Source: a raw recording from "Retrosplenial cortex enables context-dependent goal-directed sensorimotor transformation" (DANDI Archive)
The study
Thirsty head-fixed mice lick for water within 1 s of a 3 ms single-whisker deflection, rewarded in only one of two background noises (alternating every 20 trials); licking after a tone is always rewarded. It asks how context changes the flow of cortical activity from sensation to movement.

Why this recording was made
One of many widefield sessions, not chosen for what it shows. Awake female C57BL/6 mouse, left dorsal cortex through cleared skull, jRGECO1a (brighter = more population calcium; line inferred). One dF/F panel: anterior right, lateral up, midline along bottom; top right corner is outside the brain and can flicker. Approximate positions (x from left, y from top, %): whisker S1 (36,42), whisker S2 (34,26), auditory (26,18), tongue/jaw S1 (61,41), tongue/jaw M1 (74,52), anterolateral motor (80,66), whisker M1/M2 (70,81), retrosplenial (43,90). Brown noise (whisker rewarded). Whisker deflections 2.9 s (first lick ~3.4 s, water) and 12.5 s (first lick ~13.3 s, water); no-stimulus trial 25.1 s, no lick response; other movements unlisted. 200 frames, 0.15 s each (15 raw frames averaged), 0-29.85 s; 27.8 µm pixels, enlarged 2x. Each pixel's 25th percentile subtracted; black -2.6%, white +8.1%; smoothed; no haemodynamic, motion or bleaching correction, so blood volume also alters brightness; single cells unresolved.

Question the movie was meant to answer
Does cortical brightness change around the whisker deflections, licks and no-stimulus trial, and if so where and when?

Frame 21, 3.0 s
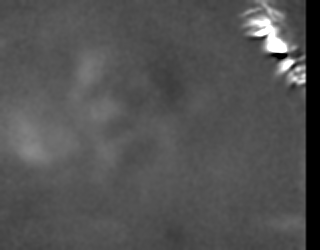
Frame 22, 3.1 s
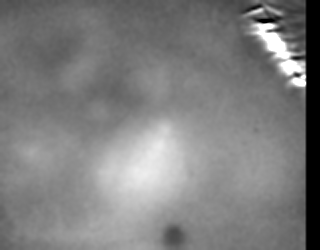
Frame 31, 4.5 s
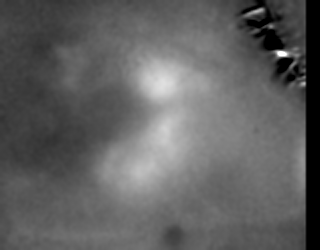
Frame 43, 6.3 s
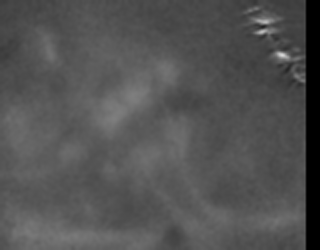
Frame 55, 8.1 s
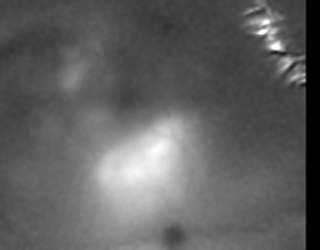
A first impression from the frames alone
Probable auditory cortex is active before limb bursts and darker than its surroundings during or just after them, repeatedly. The notes treat the collapse at 27.6 s as one coincidence, but the contact sheets suggest a pattern. About the same patch is bright at 0.8, 7.7, 11.8, 17.9, 21.3 and 26.4-27.2 s, mostly within a second before limb activity. It is darker than nearby cortex at 3.3, 4.2, 8.4, 10.2, 19.4, 22.1 and 28.1 s, during or after limb activity. Movement is known to suppress mouse auditory cortex, and continuous brown noise could supply drive to suppress. A build-up before movement would be less expected. The link to sound and movement is inference. Motion and blood volume are uncorrected.

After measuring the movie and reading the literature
Hearing-area patch lags behind as limb area flares
In this clip a patch that is probably hearing cortex is relatively bright at rest and dims in 5 of 8 flares of the limb area, but it is no brighter just before a flare than at other quiet times, and the dimming does not repeat in another session of the same mouse.

Movement alters the hearing cortex of mice, usually weakening responses to sound, while reports on its ongoing activity disagree. The first reader saw a patch beside the auditory marker that is bright before limb-area bursts and dark during or after them.

What speaks against the claim comes first. The build-up is not supported: with automatic onsets, patch brightness is 0.65% before bursts and 0.66% at other quiet times, higher in only 2 of 8. A hand-made onset list and strict quiet windows did give p=0.005 and 0.035, but from 23 clustered windows, and p=0.088 once the field mean is removed. One peak precedes a whisker deflection that the experimenter timed, which the mouse could not have prepared as its own movement. The patch is better described as fluctuating at rest.

The dimming is narrower than claimed. The named frames check out relative to the surround (73rd to 99th v 1st to 24th percentile), but absolute brightness falls in 5 of 8 bursts and rises in 3, and the mean shrinks to -0.16% without one large event. Even so, the change is among the lowest in the field and exceeds circular shifts of the trace (p=0.011), and contrast stays negative under every leave-one-out.

The patch is probably auditory: a tone in another session of this mouse brightens an overlapping spot, and tones brighten the same region in two other mice.

Across the other calcium clips relative dimming occurs in 8 of 10 and 9 of 10 bursts in two mice, but in 4 of 10 in this mouse's other session and 2 of 7 in the fourth. Absolute dimming totals 20 of 45. The one calcium-insensitive clip shows 2 of 8 relative falls.

Processing matters. The clip is one 30 s excerpt; averaging 15 frames blurs order within 0.15 s; subtracting each pixel's 25th percentile sets the zero but cannot create a time-locked fall; the display floor clips 4.6% of pixels, including the border. Scattered light, and neighbours that brighten, could produce the relative part, though not the clear absolute falls. Blood signal is uncorrected.

The source paper, in the passages read, reports tone-evoked auditory activation but no such alignment. The nearest opened result is PMC5883328, in which auditory cortex depolarises at running onset and then hyperpolarises while limb cortex stays depolarised. What is left as new is a small example.

My commitment: a known kind of movement- or arousal-linked change, about 45% likely, seen in part. That bursts are movements, and that noise matters, remains untested.

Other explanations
1. Preparatory auditory build-up (about 4%). For: averaged trace climbs for about 0.6 s; strict-quiet p=0.005 and 0.035 on the hand list. Against: 0.65 v 0.66, above rest in 2 of 8; one peak before an experimenter-timed stimulus.

2. Coincidence of slow fluctuations plus a patch chosen post hoc (about 30%). For: 8 events, 5 falls, r weaker in the second half, no repeat in the same mouse. Against: shift p=0.011 and 0.000; relative repeats in two mice.

3. Neighbours simply brighten, or scattered limb-area light raises the surround, so a little-changed patch looks dark (about 13%). For: 20 of 45 absolute falls; 3.3 s. Against: clear absolute falls at 0.9, 7.8, 9.75, 21.45 and 27.45 s (-0.77 to -2.66%).

4. Blood volume or motion (about 8%). For: uncorrected. Against: fast local change, not seen in the one control clip; a single clip cannot exclude it.

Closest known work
Nearest: PMC5883328 (opened, passages): widefield voltage imaging in mice; auditory cortex depolarises at running onset and then hyperpolarises, while limb sensorimotor cortex stays depolarised. Same: widefield, auditory v limb contrast. Differs: voltage, treadmill running, measured movement, slower scale, rise at rather than before onset. Left as new: only a single-clip calcium example with short limb-area bursts under continuous noise.

PMC6751373 (opened, passages): states that earlier studies generally report suppressed spontaneous auditory spiking during movement, with exceptions. Same sign; electrodes.

PMC8058405 (opened, passages): running raised spontaneous and lowered evoked firing on average. Opposite sign for spontaneous activity.

PMC10499203 (opened, passages): ongoing auditory activity higher in locomotion, evoked responses lower.

PMC11810104 (opened, passages): L2/3 auditory neurons mostly increase at running onset.

PMC13326863 (opened, passages): spontaneous whisking excites some auditory neurons and suppresses others, and does not change tone responses.

PMC4248668 (Schneider 2014): not in the open collection; known only through citations.

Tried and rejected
Hand-made onset list (6 of 7 falls) replaced by automatic onsets (5 of 8). Automatic tone-centroid finder failed in PB176 (picked the edge of other activity at 114,53), so the tone spot was read from the zoomed map. Local-contrast correlation maps were dominated by edges and the filter's own surround and not relied on. The atlas auditory marker (83,45) shows little change (hand list contrast -0.02 after bursts; 0.00 with automatic onsets at the lower threshold), so the effect is in the posterior-lateral part only. Bootstrap p values for quiet windows treat autocorrelated windows as independent and are optimistic.

